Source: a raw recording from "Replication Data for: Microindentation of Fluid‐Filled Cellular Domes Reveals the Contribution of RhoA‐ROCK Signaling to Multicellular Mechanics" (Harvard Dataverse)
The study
The authors use cell monolayers that form fluid-filled domes (places where the sheet lifts off the dish) and indent them with a micro-tensiometer to test the role of RhoA-ROCK signalling in multicellular mechanics. Cell type and species are not stated; a lab sheet suggests iPSC-derived choroid-plexus-like epithelium (inferred).

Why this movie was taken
It belongs to a permeability assay with 4 kDa dextran, in which nine fields were each recorded twice at '0hr' and twice at '2hr' of Rho activation, with no untreated time-matched control. This is field 1, second '0hr' run, begun 12 min after the first; it is taken as baseline, but whether activator had just been added is not recorded. Live, top view, one confocal plane, 4x/0.2 NA, 3.04 µm/pixel (field 3.1 mm wide). Grey is 488 nm-excited fluorescence, inferred to be dextran; darker means less dye in the optical section. There is no cell label, domes are not annotated, and the bright specks are unidentified. 4 frames, 78 s apart, 0 to 234 s. Contrast is fixed, with the brightest specks clipped. Dextran and drug addition times are unknown; no stimulus is recorded during the movie.

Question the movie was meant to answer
How is the dextran signal distributed across the monolayer at baseline, and does it change over about 4 min?

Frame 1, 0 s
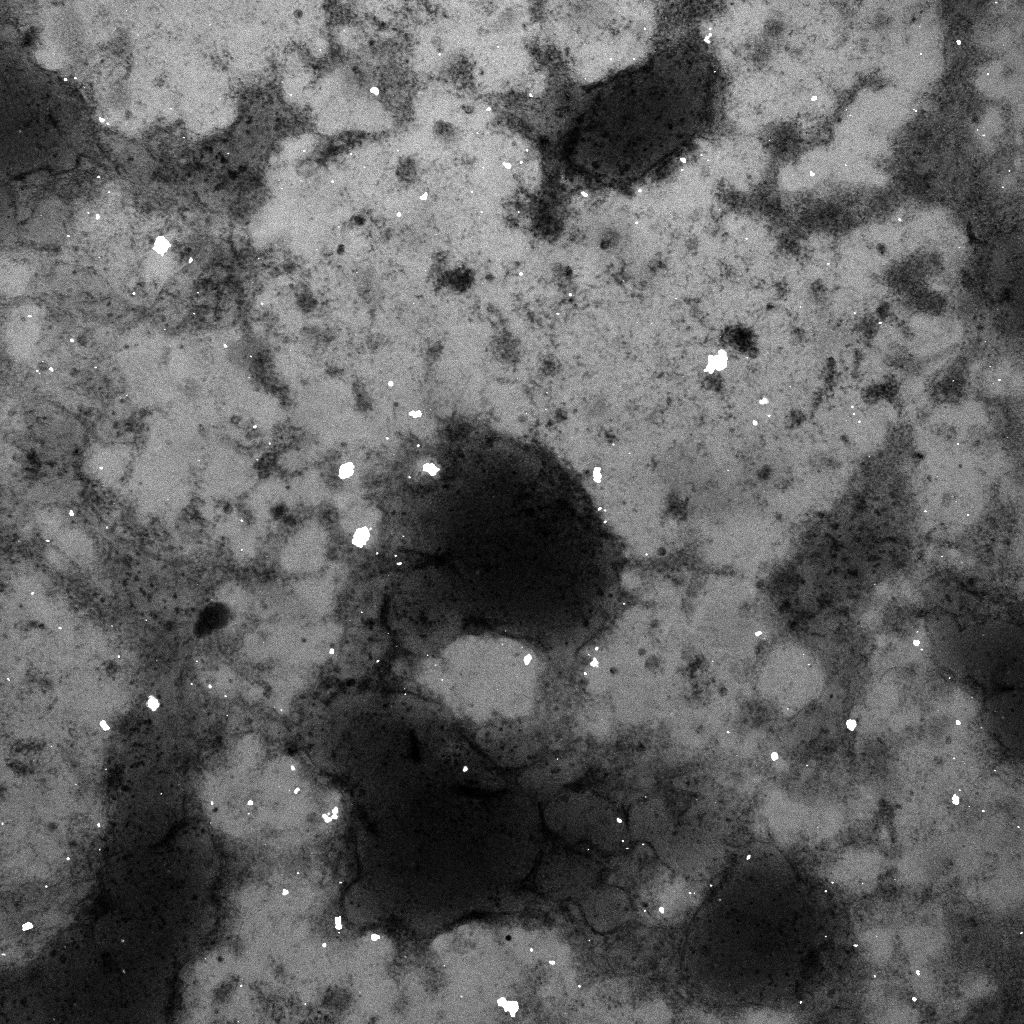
This is probably a fluid-transporting epithelium, a sheet of cells sealed to one another by tight junctions. In dome-forming epithelia generally, cells pump ions toward their basal side and water follows; where the sheet is loosely attached, trapped fluid lifts it into a blister. A dome persists only while pumping outpaces leakage and the cells' actomyosin cortex bears the tension. RhoA, through ROCK, raises myosin contractility, which can stiffen the sheet but also strain its junctions. The 4 kDa dextran tests that seal: it is small enough to cross leaky junctions, but intact ones should largely hold it back.

At this presumed baseline the tracer is strongly partitioned. Broad areas contain abundant dextran, probably medium at the imaged height, while several rounded territories, roughly 0.3 to 0.7 mm across, contain little. Their smooth, graded darkness fits domes whose fluid excludes dye, although thick tissue or raised, unlifted cells would also displace it, and the low-NA section blends heights. Thin dark lines bordering and crossing the dim territories may be folds or ridges of the sheet. Small dark patches are perhaps cell clusters or debris.

The contrast suggests a barrier that still restricts dextran in places, but one frame cannot show whether dye is leaking.

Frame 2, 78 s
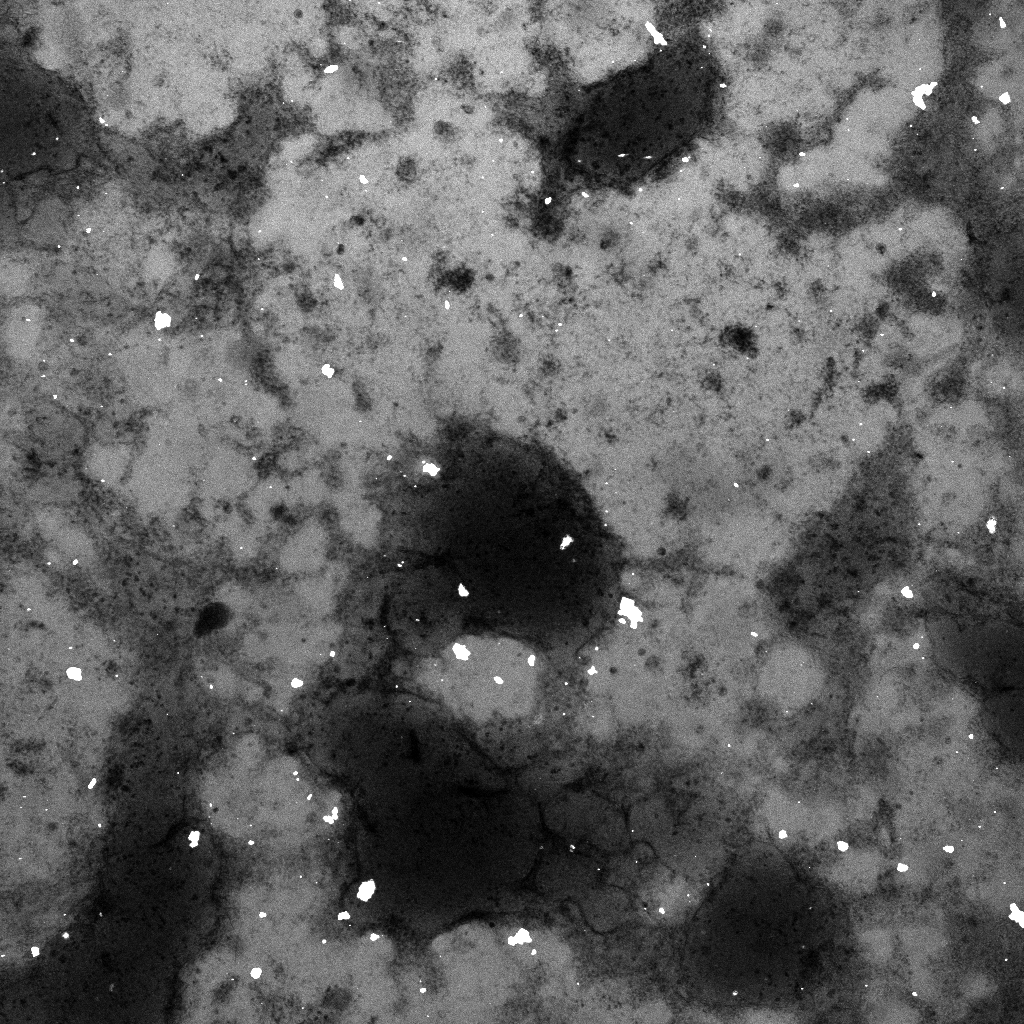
The epithelium held its partition over these 78 s: the dim territories keep their outlines and graded shading, and neither dextran entry nor dome collapse is evident. The medium itself reads about 5% dimmer along one side of the field and almost unchanged on the other, but the territories dimmed in proportion and the slope ignores cell boundaries, so it reflects the bath or the illumination rather than dye crossing the sheet. Free 4 kDa dextran should diffuse roughly 100 to 200 µm in water in that time, so unobstructed dye would probably have softened the sharper borders. Their persistence supports separation by sealed cells, or tissue occupying the space, but a slow leak across junctions could still go undetected.

The sheet also shows no visible contraction or sliding, since its fold-like lines and the small dark patches stay in register. That makes the patches more likely attached cells or clusters than loose debris.

Most bright specks have moved, only about a fifth of the larger ones stay lodged, and the larger ones have risen from about 22 to 36. They are probably particles or dye aggregates drifting or settling into the imaged layer. Those now over dark domes probably lie above the sheet, because the thick optical section blends heights; they are not evidence of dextran getting inside.

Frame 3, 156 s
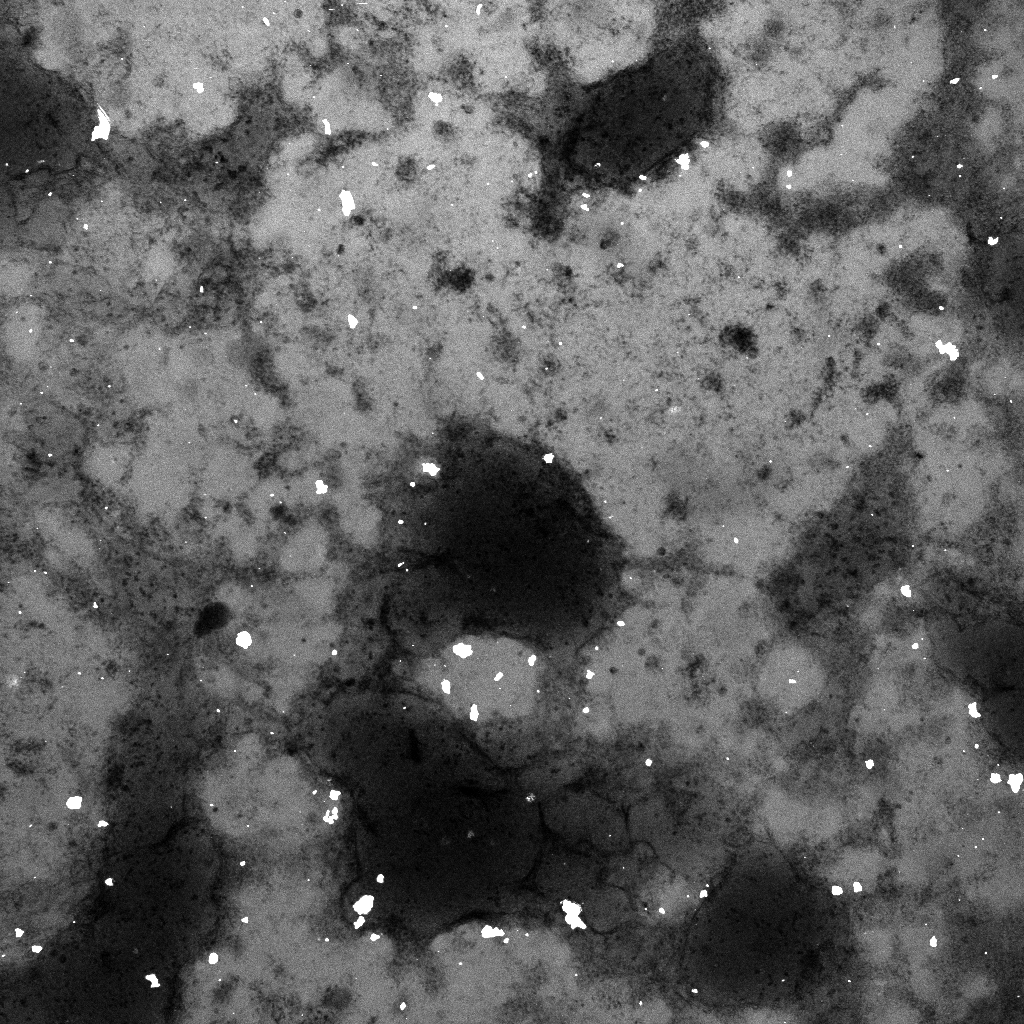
The sheet remained at steady state for another 78 s: the dim territories, their graded shading and the fold-like lines stay in place, with no detectable filling, deflation or contraction. Over the 156 s since the start, free 4 kDa dextran should spread about 200 to 300 µm, comparable to the radius of many of these territories. If they are fluid-filled domes, their continued darkness argues against a large open breach. It does not rule out slow junctional leak, and solid tissue would also stay dark.

The drifting particles offer a hint about relief. Two bright ones over the central dim territory are gone, while a few fainter, probably defocused ones now appear over it and its lower neighbour, consistent with passage above the sheet. Several others stayed in the dextran-rich pocket between those territories, and two more appeared there. That pocket is probably a medium-filled valley flanked by raised tissue, where particles settle or stick, though the drift alone could bring them there.

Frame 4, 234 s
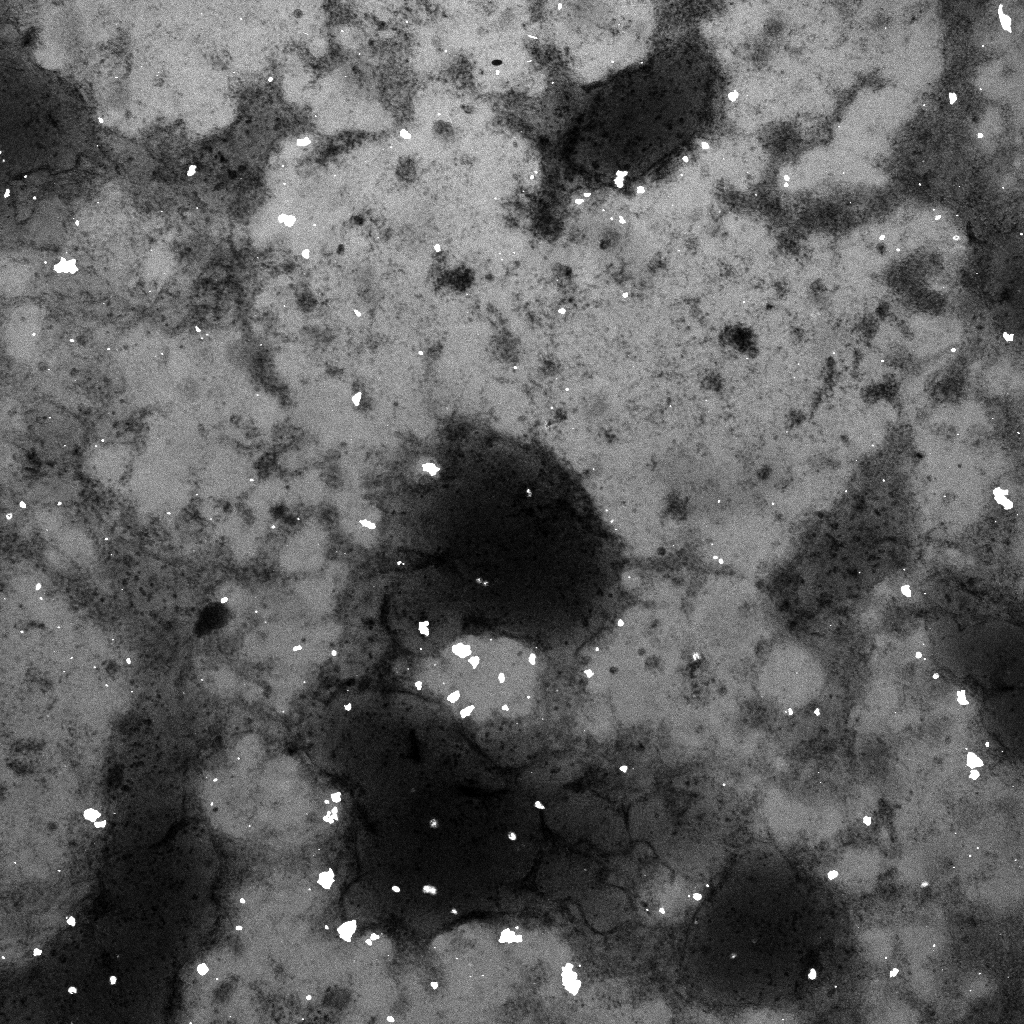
The epithelium ends this run as it began it: the dim territories keep their depth, graded shading and outlines, and the fold-like lines and attached dark patches stay in place. Over 234 s, free 4 kDa dextran could spread roughly 250 to 350 µm, enough to reach the middle of many territories, so a wide breach into any fluid-filled dome remains unlikely.

Junctional leak is only partly constrained. For a dome about 100 µm tall (a guess), a permeability of 10⁻⁶ cm/s, which would be leaky, should add about 2% of the medium's dextran level in 234 s. That would show against such dim centres, yet none brightened relative to the medium by even 1%. Very tight kidney monolayers pass 4 kDa dextran below 10⁻¹⁰ cm/s [PMC6888685], far too slowly to register. So if these are domes of that height, a marked leak is unlikely, but this run cannot rank tighter seals; solid tissue would also stay dark.

Particles kept gathering in the dextran-rich pocket between the two central territories. All earlier arrivals remained, some shifting slightly, whereas most large particles elsewhere moved on, which strengthens the idea of a valley, or a sticky surface, that traps them. More also appeared over the lower territory without any dye brightening around them, consistent with drift above an intact surface.

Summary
This is probably a fluid-transporting epithelium, sealed by tight junctions, whose domes persist while ion and water transport outpaces leak and the actomyosin cortex carries the tension. Dextran tests that seal. At 0 s the tracer was abundant over broad areas and scarce in rounded territories, mostly 0.3 to 0.7 mm across. Their graded darkness fits raised domes with little dye inside, although thick tissue would look similar.

At 78, 156 and 234 s the territories kept their outlines, shading and fold-like lines. The sheet showed no filling, deflation or contraction, so it was mechanically steady at this resolution. Over 234 s free 4 kDa dextran could spread roughly 250 to 350 µm, so the persistent contrast argues against a wide breach into any fluid-filled dome. No territory centre gained as much as 1% of the medium's dextran signal, which also argues against a marked junctional leak if they are domes about 100 µm tall. A tighter seal's leak would not show. Meanwhile the larger bright particles more than doubled across the field, probably drifting or settling in the overlying medium, and many collected in the dextran-rich pocket between the two central territories.

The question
The movie answers partly. The distribution is clear at 0 s: dextran is patchy, high across broad areas and low in discrete rounded territories, with intermediate zones between. This spatial pattern does not change over 234 s. The overall signal does fall slightly, by about 6% at one side of the field and 1% at the other, mostly by 156 s. Territories and medium dim together, so the fall looks like a change in bath or illumination, not dye crossing the cells.

The movie does not establish why the territories are dark. Dye-free dome fluid, solid tissue and sheet height remain possible in one thick optical section. Dome transport is also uncertain if these are choroid-plexus-like cells: choroid plexus secretes toward its apical side across relatively leaky junctions [PMC5508927], so a fluid pocket beneath the sheet would need a different polarity or route. Permeability cannot be measured without dome height and dye addition time. It also cannot say whether RhoA activation had begun, so "baseline" remains an assumption.

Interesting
1. Particles accumulate in the pocket between the central territories, from one at 0 s to about eight at 234 s. They rise across the whole field too, but the pocket gains proportionally more and keeps its arrivals, while about four in five large particles elsewhere move on between frames. The sheet's relief, or a sticky apical surface, may trap them. I am confident of the accumulation and retention, but unsure of the cause. Tracking inert beads over a z-stack would test it.

2. Two other fields from this second run also gain particles and dim by a few to about ten percent, whereas one field from the first run does neither. Something may have disturbed the medium between runs, such as mixing or an addition, though focus or lamp drift could explain the dimming. Confidence is low. A log of additions would settle it, and matters because it bears on whether this is a true baseline.

3. Beside the lower central territory, thin dark lines divide a moderately dim zone into small compartments, unchanged throughout. These could be shallow or merging domes, or folds left by collapsed ones. In another field, similar lines kept much of their layout about 160 min later, after nominal Rho activation, so such structures can be long-lived; its dim territories also stayed far darker than the medium. Confidence in the identity is low. Membrane and F-actin labels, with hours-long imaging, would distinguish these.

4. Some rounded bright patches are smooth, while most dextran-rich areas carry fixed dark mottling. The smooth patches may be deeper medium, or domes that have already admitted dextran; the mottling may be cells reaching the optical section. Confidence is low, and particles lodged in the central pocket favour open medium there. Confocal z-stacks with a cell label and a second, larger dextran would test this.

